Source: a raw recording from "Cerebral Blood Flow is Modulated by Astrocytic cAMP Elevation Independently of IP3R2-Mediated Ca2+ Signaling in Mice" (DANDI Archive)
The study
Astrocytes wrap the brain's blood vessels. The authors ask whether raising astrocyte cAMP changes vessel diameter, and whether that needs calcium release through IP3R2. Mouse cortical astrocytes express bPAC, an adenylyl cyclase that makes cAMP under blue light, delivered by AAV. Astrocyte cAMP, astrocyte calcium or labelled plasma is imaged; controls, IP3R2 knockouts, startle and whisker stimulation serve as comparisons.

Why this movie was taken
It is one of several astrocyte-calcium recordings with different blue-light pulse lengths, in bPAC and control mice; it was not picked for its content. A male C57BL/6J bPAC mouse, about 10 weeks, under ketamine-xylazine, is filmed over somatosensory cortex with a one-photon macroscope (560 nm excitation). Left: red astrocyte calcium indicator, brighter as calcium rises; vessels dark, single cells unresolved. Right: smoothed raw brightness change from the first 14 s (mid-grey none, white brighter, black dimmer; ±42.9%). Blue light is on 14.2-17.2 s; an even flash then is light leak. The clip runs 0-89.4 s, 0.6 s per frame, three raw frames averaged, cut from a longer recording. Blood volume, movement and bleaching also alter brightness; motion and bleaching are uncorrected. Scale unknown; orientation may be rotated or mirrored.

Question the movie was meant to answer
Does the astrocyte calcium signal change after light activation of bPAC, and if so when, where and in which direction?

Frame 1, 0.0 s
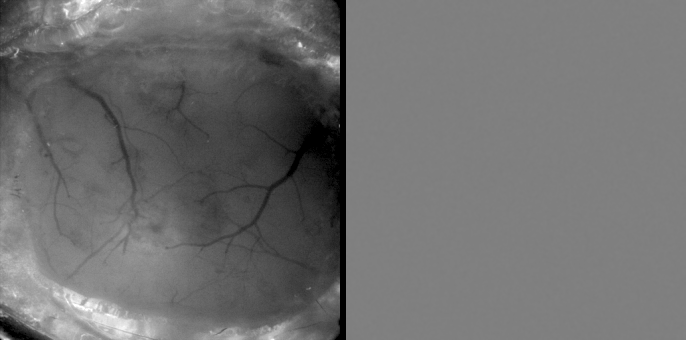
Astrocytes in the somatosensory cortex are at rest here, before any blue light. They tile the tissue and press their endfeet against its blood vessels, where they can sense transmitters and influence vascular tone. Much of their calcium signalling starts at Gq-coupled receptors, whose IP3 opens IP3R2 channels on the endoplasmic reticulum. cAMP belongs to a parallel pathway, normally driven by Gs-coupled receptors such as β-adrenoceptors. bPAC bypasses the receptors and makes cAMP directly from ATP, so the coming pulse asks whether cAMP alone can move astrocyte calcium.

The indicator gives a diffuse glow across the exposed cortex, pooled from many astrocyte bodies, fine processes and endfeet. Branching surface vessels cross it as dark trees, because blood carries no indicator and haemoglobin absorbs the excitation light. Arteries and veins cannot be told apart reliably here. The bright rim is probably bone and window edge, so it says little about astrocytes.

The change map is almost uniformly neutral, so no patch of cortex departs from its own 14 s average. That fits quiet astrocytes, and in other work ketamine-xylazine strongly suppresses their spontaneous calcium events. Because the map is relative, it cannot give resting calcium itself, and small single-cell events would be averaged away.

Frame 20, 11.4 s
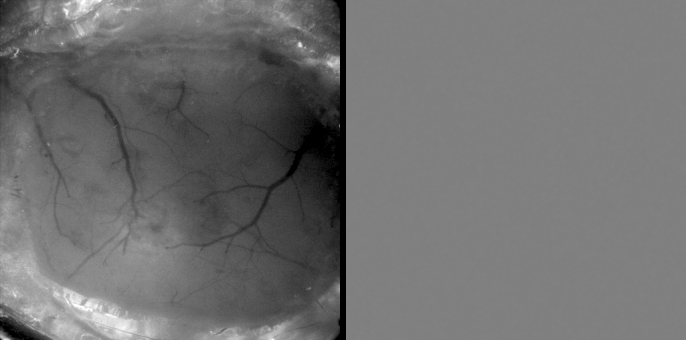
The astrocyte network stays quiet through the first 11.4 s: the change map remains neutral throughout, with no patch, wave or vessel-following band of calcium rising or falling. The surface vessels also keep their paths and apparent widths, so no obvious change in vascular tone or blood volume is altering the indicator's brightness.

This steadiness is informative because the 560 nm imaging light has been on all along. bPAC's flavin absorbs blue light and hardly any at this wavelength, so imaging itself should make little cAMP, and no calcium drift suggests otherwise. The map cannot exclude a low, constant cAMP level, which would simply be part of the baseline. Bleaching and movement are also too small to register over these seconds. A later change well above this flat record, and outlasting the light-leak flash, would therefore be hard to dismiss as spontaneous activity.

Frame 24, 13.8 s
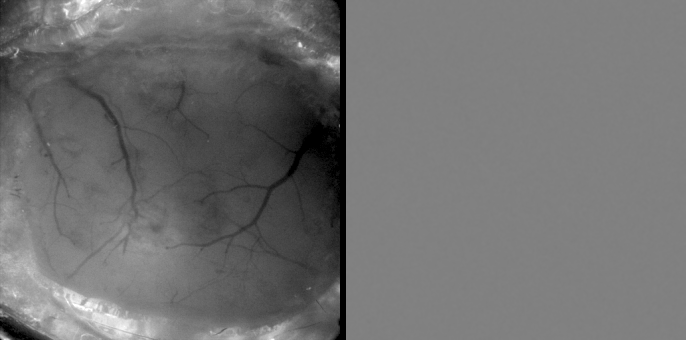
The astrocytes did not visibly change their calcium up to this last frame before the blue pulse. The change map stays neutral from 11.4 to 13.8 s, and the surface vessels keep their course and calibre, so the cortex enters stimulation without an astrocyte calcium wave or an obvious vascular shift already under way.

"Quiet" still needs a limit. Averaged over regions the indicator stays within about 0.4% of baseline, so even a small shared calcium change or fast bleaching is excluded, but single cells are unresolved and brief local events would be averaged away. The frames therefore rule out a shared calcium event rather than all astrocyte activity. bPAC is presumably still mostly in its dark state, with cAMP set by the cells' own cyclases and phosphodiesterases. Once lit, bPAC has to build up cAMP before anything downstream can act, so a calcium effect could lag behind light onset, whereas light leak should start and stop with the pulse.

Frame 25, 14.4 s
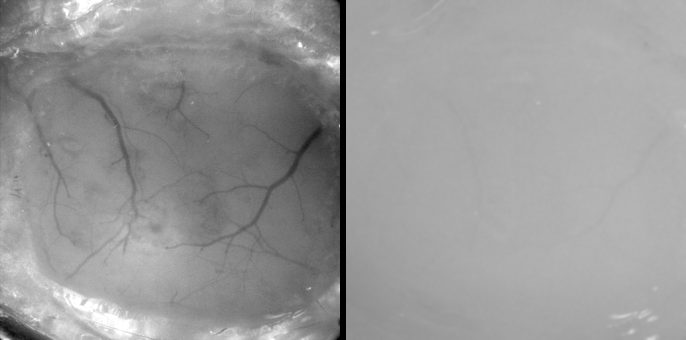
BPAC is now receiving blue light, so the astrocytes have presumably begun converting ATP to cAMP, but this frame does not yet show a calcium response. The whole change map brightens in one step, including the bone and window rim and the glints on it, where there should be little astrocyte signal. A calcium rise would more likely follow the astrocyte-filled cortex and vary between regions, so light leak is the simplest reading.

The larger surface vessels stand out faintly because they brighten less than the tissue around them. Haemoglobin absorbs blue light strongly, which probably explains this. Dilation is unlikely, since the vessels keep their visible widths.

A small early calcium change could be hidden under the flash. Blue light can also directly brighten some red calcium indicators, so even a signal that outlasts the pulse would need the control mice for comparison.

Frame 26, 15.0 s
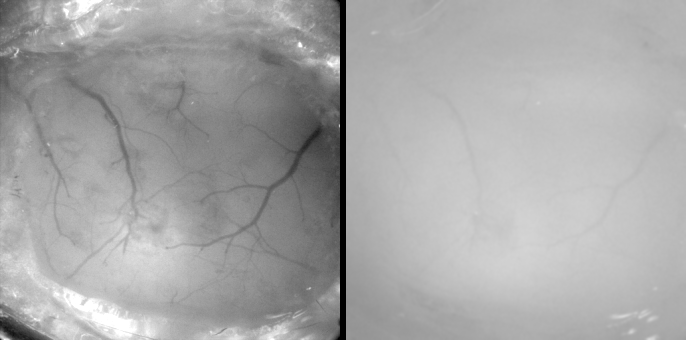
Astrocytes have probably begun to raise cytosolic calcium, because the cortex now brightens well beyond the initial flash. Between 14.4 and 15.0 s the cortex goes from roughly 15% to 22-26% above baseline, while the bone and window edge gains only 2-3 points. A constant leak that was only partly averaged into the first frame would have grown everywhere with the same pattern.

A rise within a second of light onset is fast but within bPAC's reach: in neurons, a 50 ms flash on bPAC opens cAMP-gated channels with a peak at about 1.2 s [PMC8522238]. Blue light can also directly brighten some red indicators [PMC3586699]. That is less likely here, because two control mice of this study show no lasting rise after 0.2 s and 1 s pulses, although they were other animals with shorter pulses.

The vessels and a patch where small branches converge lag slightly behind. Blood lacks indicator, so that may explain the lag as well as the absorption I invoked earlier. Visible calibres hold, so dilation is not evident.

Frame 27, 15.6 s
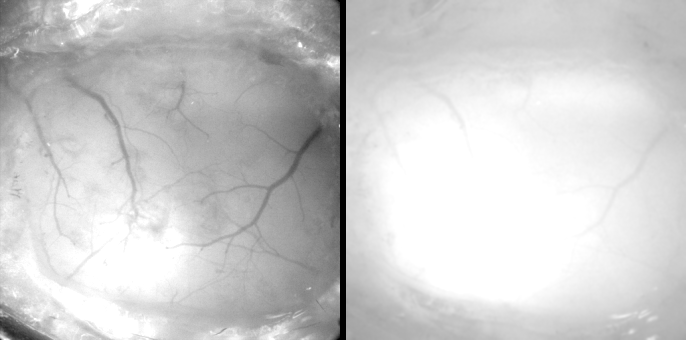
Astrocytes across the cortex are probably now raising cytosolic calcium together, about 1.4 s after light onset. Between 15.0 and 15.6 s the indicator jumps beyond the map's +42.9% ceiling over a large region. Taking off the flash seen at 14.4 s, its own rise goes from about 7-8 points to 23-32 points, while the bone edge gains roughly half as much in this step as the cortex. The raw view, mostly not saturated, shows a larger rise on the side of the converging branches, 45% or more, than on the opposite side, about 39%. Both sides steepen in the same 0.6 s, so no travelling wave is seen.

A steady leak cannot produce this regional acceleration. The delay and steepening suggest calcium release that feeds itself, perhaps through IP3R2 driven by Epac-phospholipase C signalling. PKA may be too slow for the first seconds: in neurons, PKA activity driven by a related cyclase peaked only after about 2 min [PMC8522238]. The frames cannot identify the route.

Vessel calibres hold, and added blood would darken the tissue. The regional pattern may reflect light intensity or AAV expression.

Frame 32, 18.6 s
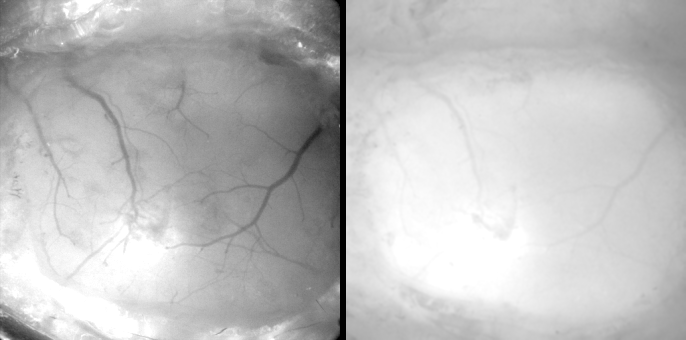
Astrocytes probably reach their calcium peak around light-off and then begin to clear it. The cortex brightens to about 50-60% above baseline by 16.8 s in the raw view, with nearly all of it beyond the map's ceiling, but some 15 points of that is leak. At 17.4 s the light is off: the window glints go and the cortex drops by 12-14 points in one step, to 36-47%. That step matches the flash seen at onset, so the astrocyte signal itself had levelled off near its maximum rather than fallen. Only afterwards does it decline, by 3-4.5 points each 0.6 s, to about 30-38% in most cortex by 18.6 s.

The signal stays strongest below the converging branches. Its shrinking saturated area is decay through the ceiling, not a retreating wave.

bPAC's effect outlasts light by seconds in other work, so cAMP should outlast this peak, and pumps may already outpace release. In the same mouse, a 1 s pulse left the signal climbing for about 2 s after the light, which a photoactivated indicator would not do; this strengthens the case for calcium. The rim also stays raised, so it probably collects scattered indicator light and is not a clean leak reference. Visible vessel calibres hold.

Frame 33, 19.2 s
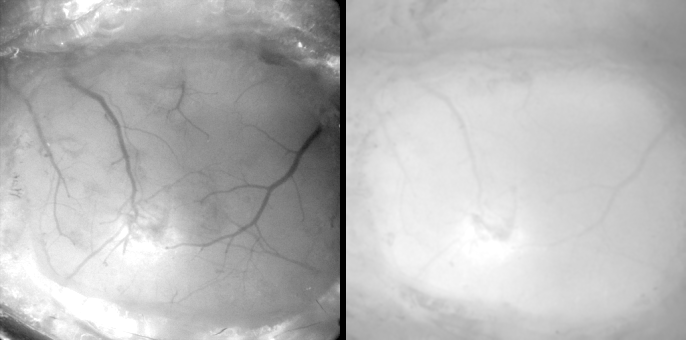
Astrocyte calcium is probably still being cleared, about 2 s after light-off. The cortex drops together by 3-4 points in 0.6 s, to roughly 27-34% above baseline, while the bone edge falls by about 2. Pumps moving calcium into the endoplasmic reticulum and out of the cell could do this, slowed by the indicator's own calcium release. If bPAC behaves as in other work, cAMP is still high, so calcium would not simply follow cAMP level.

Only tissue just below the converging branches stays beyond the ceiling. It probably peaked higher, though slower local clearance is possible. Because the map is relative, more indicator alone should not raise it; stronger bPAC expression, more blue light or less background fluorescence could.

A fine branch reappears there as saturation lifts, on its original course. No change in vessel calibre is evident.

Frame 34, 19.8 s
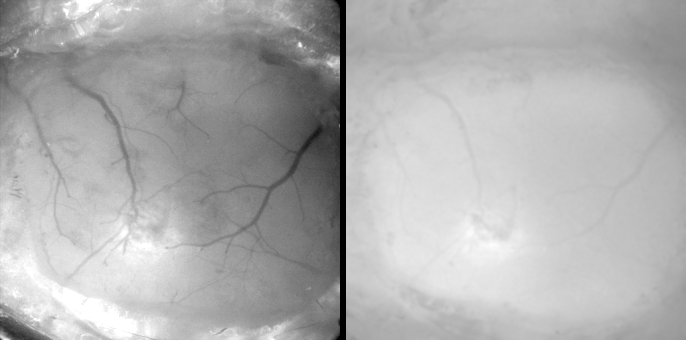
Astrocytes are probably still clearing calcium across the whole cortex, about 2.6 s after light-off. Most of the cortex falls by another 3-4 percentage points in 0.6 s, to about 24-30% above baseline. Regions fall together with no moving front, which favours each cell lowering its own calcium over a wave withdrawing through the network.

The strongest region, just below the converging branches, has now dropped to about 37%, under the map's ceiling, so it is declining too rather than holding a plateau. It still exceeds nearby cortex, while the adjoining patch remains lower. This fixed contrast suggests local differences in bPAC, indicator or light, perhaps around an AAV injection site, though that is a guess.

If bPAC still keeps cAMP high, it is not sustaining the early calcium level, so release may have shut off, stores may have partly emptied, or pumps may simply outpace what release remains. Vessel calibres show no clear change.

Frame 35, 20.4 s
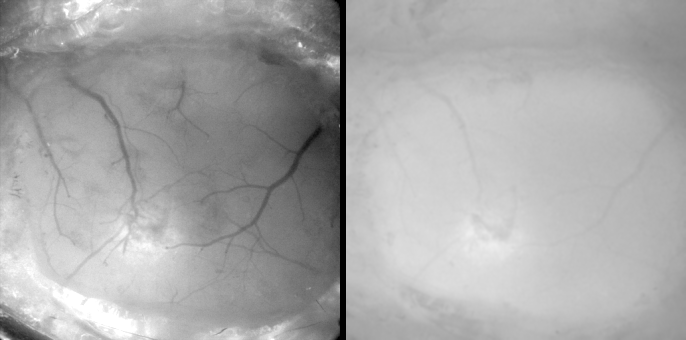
Astrocyte calcium is probably still being cleared everywhere, now a little more slowly. Over 0.6 s most of the cortex loses about 3 percentage points, to about 21-26% above baseline, and the strongest region below the converging branches loses about 4, to 33%. A fall that slows as it nears baseline is what pumps would give, since they remove less calcium as less remains, though a smooth slowing alone does not identify the process.

Some thin branches, including one running away from the strongest region, look slightly more distinct against the tissue in the change map. More blood in them could do that, but the large vessels' contrast is only about 8-9% of the tissue signal, as in the frames before, and the tissue has not shifted. Neither the width nor the course of any vessel clearly changes. Blood simply lacking indicator beside still-bright astrocytes explains the outlines, so this is no sign of a vascular response.

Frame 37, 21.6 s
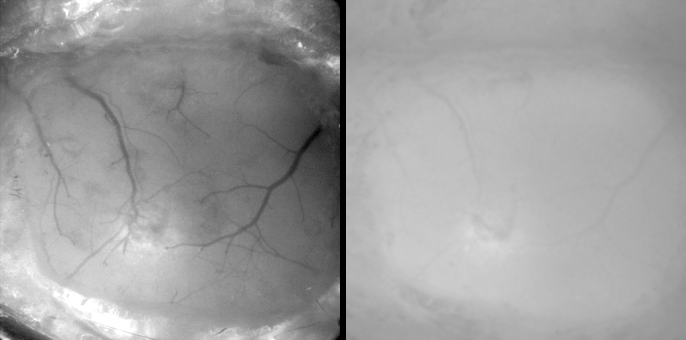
Astrocyte calcium is probably still being cleared, and the recovery keeps slowing. Over 1.2 s most of the cortex loses roughly 5 percentage points, to about 17-22% above baseline, so each 0.6 s step is now smaller than the one reported at 20.4 s. No region rebounds and no front moves through the tissue.

The strongest region, below the converging branches, falls by a similar or slightly larger amount and its excess over neighbouring cortex narrows a little. That fits astrocytes there having peaked higher and recovering at much the same fractional rate, and weakens the slower-clearance idea I raised at 19.2 s. Uniform kinetics suit shared pump rates, but also a photoactivated indicator relaxing.

The fine branches I flagged at 20.4 s remain faintly darker than the tissue, without darkening further or widening. Vessels lacking indicator would look like this while the surrounding astrocytes stay bright, so I still see no convincing vascular response.

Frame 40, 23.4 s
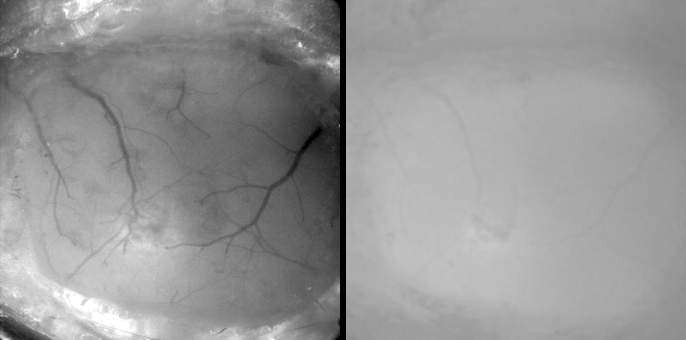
Astrocyte calcium is probably still falling toward rest about 6 s after light-off, but recovery has slowed to a shallow tail. Most of the cortex loses only about 3-5 percentage points over 1.8 s, leaving it very roughly 14-18% above baseline. Each 0.6 s step now removes clearly less than the steps around 21 s. The fall is smooth and shared, without a rebound or a moving front.

The tail could be pumps working on little remaining calcium, or a small leak or entry that persists while cAMP is still high. A photoactivated indicator relaxing slowly remains possible. Whether the signal stops at baseline, stays above it or passes below should help distinguish these.

The strongest region, below the converging branches, keeps losing its excess. The arc-shaped patch beside it stays lower in a fixed position, so it probably reflects local vessels or sparse indicator. Surface vessels remain faintly darker than tissue, without visible widening.

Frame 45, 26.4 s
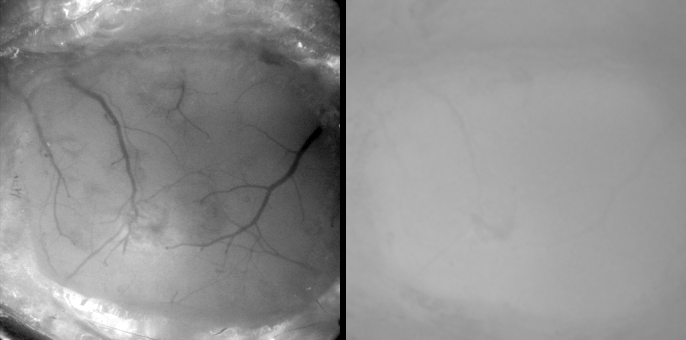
Astrocyte calcium is probably settling into a slow tail about 9 s after light-off. Most of the cortex loses only another 2-3 percentage points in 3 s, to roughly 11-16% above baseline, with no rebound, moving front or undershoot. The fall from 19.2 to 23.4 s roughly halved the signal; that pace would have brought it to about 8-11% by now, so a second, slower process seems likely.

Calcium entry or store leak kept up by lingering cAMP could oppose the pumps. Less blood in the tissue could also brighten it, though no visible vessel narrows.

The strongest region, below the converging branches, has lost most of its excess over the tissue next to it, which argues against a persistent calcium source just there. A broad gradient remains, however: cortex on that side sits near 16%, against 11-12% on the opposite side, about the same ratio as at 19.2 s. That fits fixed regional differences in bPAC, indicator or light. The neighbouring arc-shaped patch stays lower and fixed.

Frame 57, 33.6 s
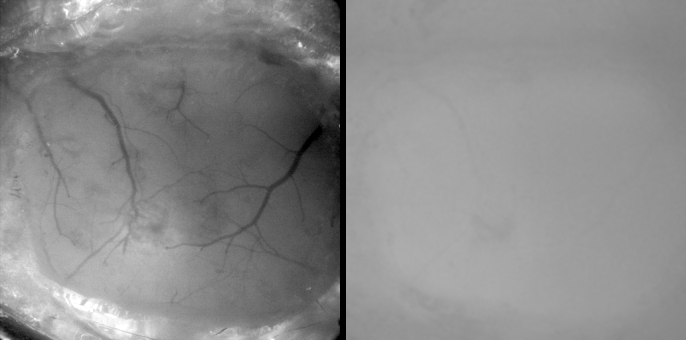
Astrocyte calcium probably remains modestly raised 16 s after light-off and is still easing toward rest. Most of the cortex loses only about 2.5-3 percentage points over 7.2 s, leaving it roughly 9-13% above baseline. At this pace halving would take some 20-25 s, against about 4 s earlier, which strengthens the case for a second, slower process. Lingering cAMP could feed a small calcium leak or entry that nearly balances the pumps. Not all of this slow fall need be calcium: in two control mice of this study the indicator drifts down by about 1 point over the same interval.

No region rebounds, and the former strongest region now blends into the cortex on its own side, which stays brighter than the opposite side. The arc-shaped patch keeps its place and stays slightly lower.

The vessel outlines fade in the change map as the tissue signal falls, in near proportion to it. That fits vessels simply lacking indicator; visible calibres hold.

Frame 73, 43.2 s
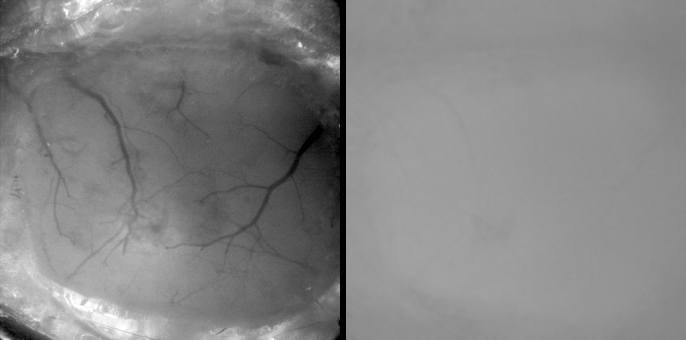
Astrocyte calcium is probably still drifting toward rest 26 s after light-off. Over 9.6 s most of the cortex loses another 2-3 percentage points, leaving it roughly 7-10% above baseline. The tail is therefore decaying rather than holding a plateau, and no region rebounds or dips below baseline.

In neurons, cAMP-gated current after a brief bPAC flash halves in about 10 s [PMC8522238], so a small calcium entry or leak tied to bPAC's activity could shrink on this timescale. cAMP itself may last longer, depending on phosphodiesterases, and the movie does not report it. Bleaching or other slow drift also matters: in two control mice of this study the cortex has sunk 2-3% below its starting level by this time, so part of the fall may not be calcium, and the remaining rise may be larger than it looks.

The signal fades across the cortex together, and the arc-shaped patch stays slightly lower in the same place. Visible vessel calibres hold, so the fall has no obvious vascular cause.

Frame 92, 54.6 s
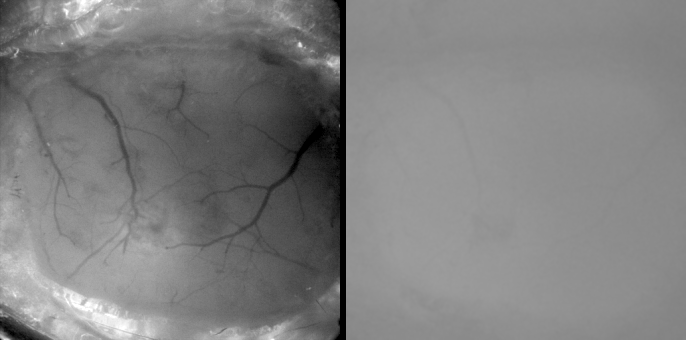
Astrocyte calcium is probably still easing toward rest 37 s after light-off. Over 11.4 s most of the cortex loses about 2 percentage points, leaving it roughly 5-8% above baseline, with no rebound, wave or undershoot. The side with the arc-shaped patch and the opposite side lose nearly the same number of points, although the first stands higher. Pure decay of one process would have taken more from the brighter side, so an even drift such as bleaching probably contributes.

The astrocytes have not visibly pushed calcium below its starting level so far. A small residual calcium entry under lingering cAMP remains possible beneath that drift.

The large vessel leading to the converging branches looks a little darker against the tissue than at 43.2 s, and the vessel on the opposite side does so too. The extra contrast is only a few tenths of a percent and wavers, and the tissue has not moved. A slight fluctuation in blood content is possible, but no vessel widens measurably.

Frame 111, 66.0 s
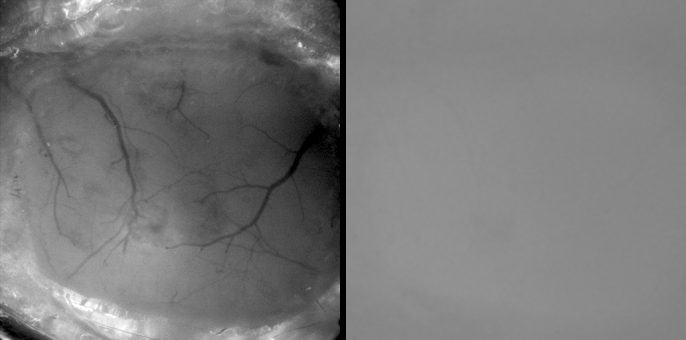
Astrocyte calcium is probably still edging toward rest 49 s after light-off. Over 11.4 s most of the cortex loses another 2-3 percentage points, leaving it roughly 3-5% above baseline, with no rebound, wave or undershoot. The bone edge loses about 2 points as well, nearly as much as the cortex, although its own signal had been much smaller. So a large share of this late fall is common to tissue and bone, as bleaching or lamp drift would be, and less of it is specific to astrocytes.

A residual calcium entry that fades as bPAC's effect wanes could still supply the rest. Even a later dip of a few percent below baseline would not by itself show lowered calcium.

The arc-shaped patch is a little less distinct but still lower than its surroundings. The large vessel's outline comes and goes by tenths of a percent without any movement of the tissue, so small changes in blood content are possible. Visible calibres hold.

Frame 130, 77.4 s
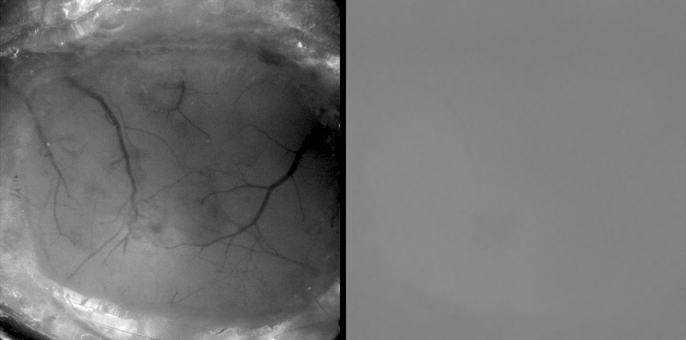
Astrocyte calcium is probably near its pre-light level 60 s after light-off, although drift now limits what can be said. Over 11.4 s most of the cortex loses another 2-2.5 percentage points, leaving it roughly 1-3% above baseline. There is no wave, rebound or clear dip below baseline.

The pace has hardly slowed since about 43 s, whereas a single decaying process should flatten as it nears rest. The bone edge again loses about 2 points, almost as much as the cortex, so slow bleaching or lamp drift probably supplies much of this fall and I would not read the late tail as calcium or cAMP kinetics alone. In two control mice of this study the cortex has drifted about 5% below its start by this time, so a small lasting calcium rise could be hidden here. Most of the broad response was nonetheless reversible, as pumps restoring calcium would make it.

The brighter side loses a little more, so the cortex is becoming more even. The arc-shaped patch remains just detectable. Visible vessel calibres hold.

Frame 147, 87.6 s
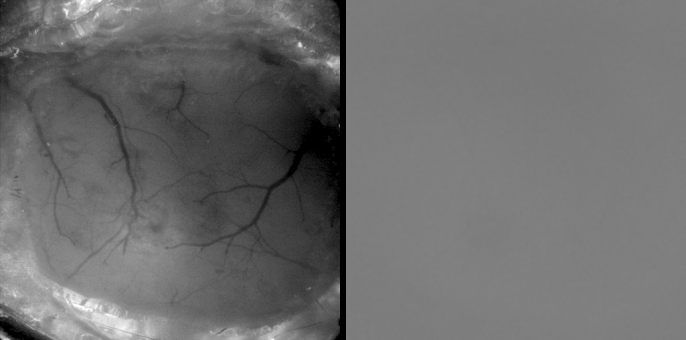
The astrocyte indicator has returned to about its pre-light level 70 s after light-off, so calcium is probably close to rest. Over 10.2 s most of the cortex loses another 2-3 percentage points and now sits between baseline and about 1% below it. The bone edge, where few astrocytes contribute, is about 2% below. This shared drift, at nearly the pace of earlier intervals, suggests bleaching or lamp drift rather than astrocytes actively lowering their calcium. Two control mice fall nearly 6% below their start by this time, so a small residual rise could be masked.

The large vessel's outline and the arc-shaped patch are barely visible in the change map, as expected once the surrounding indicator signal is gone. Visible vessel calibres hold.

The movie therefore shows a fast, broad, largely reversible rise that levelled off around the end of the pulse, with no later wave or convincing undershoot. Pumps restoring calcium after a bPAC-driven rise explain this best. Control mice given 0.2 and 1 s pulses show no such rise, so bPAC is probably needed, although no control with a 3 s pulse was compared.

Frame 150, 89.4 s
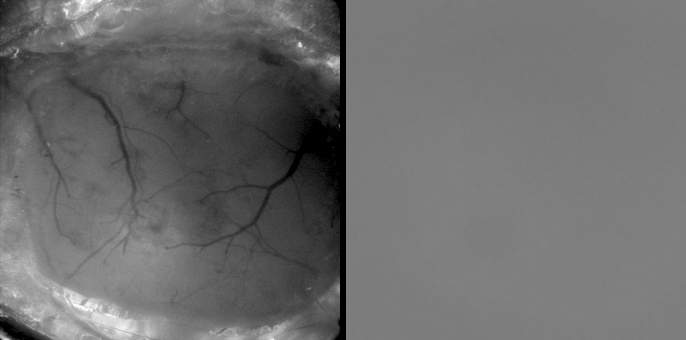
The astrocytes did not visibly change their calcium over these last 1.8 s. The cortex stays within about 1% of its pre-light level, 72 s after light-off, with no rebound, wave or further dip. The arc-shaped patch remains barely darker than its surroundings. A very faint trace of the large vessel also remains, a few tenths of a percent below the tissue, with vessel widths and courses unchanged.

The astrocytes are therefore probably back near resting calcium, but a level this close to baseline cannot separate true rest from a small residual rise offset by bleaching. That offset could be several percent, since two control mice end nearly 6% below their start. The level also says nothing direct about cAMP, which phosphodiesterases have probably lowered by now. Within this clip no delayed second calcium phase follows the early rise, though a slower one could lie beyond it.

